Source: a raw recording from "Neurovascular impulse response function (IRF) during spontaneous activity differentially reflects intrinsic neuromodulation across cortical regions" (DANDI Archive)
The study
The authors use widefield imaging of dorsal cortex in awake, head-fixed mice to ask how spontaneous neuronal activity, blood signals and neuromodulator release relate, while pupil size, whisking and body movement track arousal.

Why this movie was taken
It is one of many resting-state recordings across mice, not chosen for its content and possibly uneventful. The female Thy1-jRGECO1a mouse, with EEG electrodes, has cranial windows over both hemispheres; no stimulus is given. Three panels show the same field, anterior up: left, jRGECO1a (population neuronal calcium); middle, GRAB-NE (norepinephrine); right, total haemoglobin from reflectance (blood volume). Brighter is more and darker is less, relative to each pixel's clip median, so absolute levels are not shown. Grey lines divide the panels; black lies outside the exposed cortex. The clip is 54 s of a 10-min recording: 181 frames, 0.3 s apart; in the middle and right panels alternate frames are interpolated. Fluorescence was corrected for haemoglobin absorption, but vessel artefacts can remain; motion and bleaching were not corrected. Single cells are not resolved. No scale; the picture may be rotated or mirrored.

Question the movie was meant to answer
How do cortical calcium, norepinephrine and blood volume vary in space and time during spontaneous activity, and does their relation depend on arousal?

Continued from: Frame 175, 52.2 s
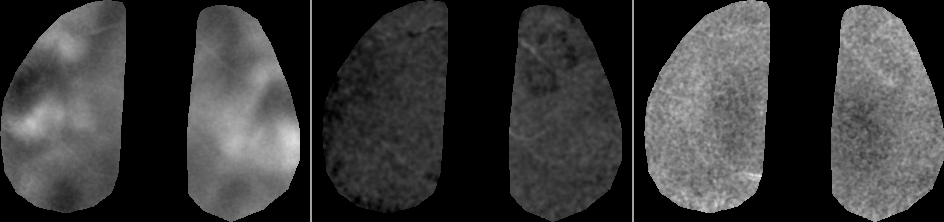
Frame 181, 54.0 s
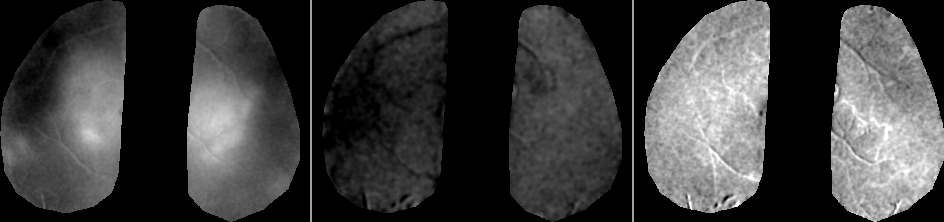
Lateral firing widens into a bilateral burst and then gives way to medial firing, repeating the lateral-to-central sequence as vessels refill. At 52.5 s, active populations form a transverse band across both hemispheres; by 52.8 s firing extends posteriorly, with the first hemisphere's lateral cortex strongest. It fades by 53.4 s, leaving only small lateral foci at 53.7 s. By 54.0 s medial and central neurons fire on both sides beside deep anterolateral lows, perhaps through recruited inhibition and shared thalamic or callosal drive.

Central blood volume bottoms near 52.8 s, rises by 53.4 s first in the second hemisphere's lateral-central and the first's lateral cortex, then fills most tissue and branching vessels. The lag of about a second fits the earlier burst; the new medial firing comes too late. The second hemisphere's quiet anterolateral cortex fills least, supporting local coupling.

GRAB-NE dims mainly in the first hemisphere's lateral cortex, although both sides refill. Neither simple absorption nor global norepinephrine withdrawal readily explains that asymmetry; displaced vessel edges suggest motion may contribute.

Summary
The cortex passes from an aroused, moving state into quiet, and its neurons, norepinephrine and blood change with it. From 2.4 to 11.7 s, with a wide recorded pupil and body movement, calcium was raised in every region, up to about 11% medially, and GRAB-NE climbed to about 4% above its median at 9.6 s. Calcium fell within about a second near 12 s as movement stopped. GRAB-NE then declined through repeated swings while the pupil shrank from about 65 to 26%. From about 25 s lateral populations dominated, alternating between silence and bursts often shared across hemispheres (39.3, 43.2, 46.5, 52.8 s). Lateral firing gave way to medial or central firing in the opening seconds, at 15.9–17.7, 19.5–20.4 and 52.5–54.0 s.

Blood drained and refilled across both hemispheres, with wide losses near 9.6, 15, 20, 23 and 31 s and mainly central ones near 36, 42 and 50 s. Uncorrected bleaching may exaggerate the late GRAB-NE decline, but not its early rise.

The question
Calcium varied fastest, as regional, often bilateral patterns. Local blood followed local calcium by about 0.6–1.2 s throughout. Cortex-wide blood swings did not follow cortex-wide calcium; in other work such global swings track pupil size [PMC4922613]. Slow changes in calcium and GRAB-NE both tracked the pupil (correlations about 0.8). GRAB-NE was the most uniform, and its fast swings opposed blood volume without clear lag (correlation about −0.65). Norepinephrine-driven constriction is plausible. Vessels and the anterior tangle show residual absorption, yet in another mouse a sensor insensitive to norepinephrine showed no such inverse relation. Exceptions (11.4, 50.4 s) show the relation is not fixed.

Arousal dependence is partly answered. As arousal fell, GRAB-NE swings shrank and calcium shifted from a sustained, medial elevation to lateral bursts, but neither the local calcium–blood lag nor the sign of the GRAB-NE–blood relation clearly changed. This is one transition in one animal.

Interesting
1. Lateral firing repeatedly precedes medial or central firing, with near-mirror foci in the two hemispheres. This could be a recurring network sequence carried by callosal or thalamic drive. I am moderately sure it recurs, but unsure of its cause. Lagged analysis of all ten minutes with EEG, then silencing callosal or thalamic input, would test it.

2. Equal calcium bursts earn unequal blood responses: the strongest shared lateral burst (39.3 s) raised local blood only weakly, whereas anterolateral firing at 30.3–31.2 s was followed by about 1 µM or more. Firing duration, region or a wider constriction may set the gain. My confidence is low to moderate. Comparing responses to matched local optogenetic stimulation would separate these.

3. GRAB-NE rose as blood fell, within the 0.6 s sampling, in aroused and quiet periods alike. Norepinephrine may pace the cortex-wide vascular swings, or a shared error may link the signals. My confidence is moderate that the inverse relation exists, low on cause. Faster sampling, the mutant sensor in matched arousal transitions, and adrenergic blockade would test it.

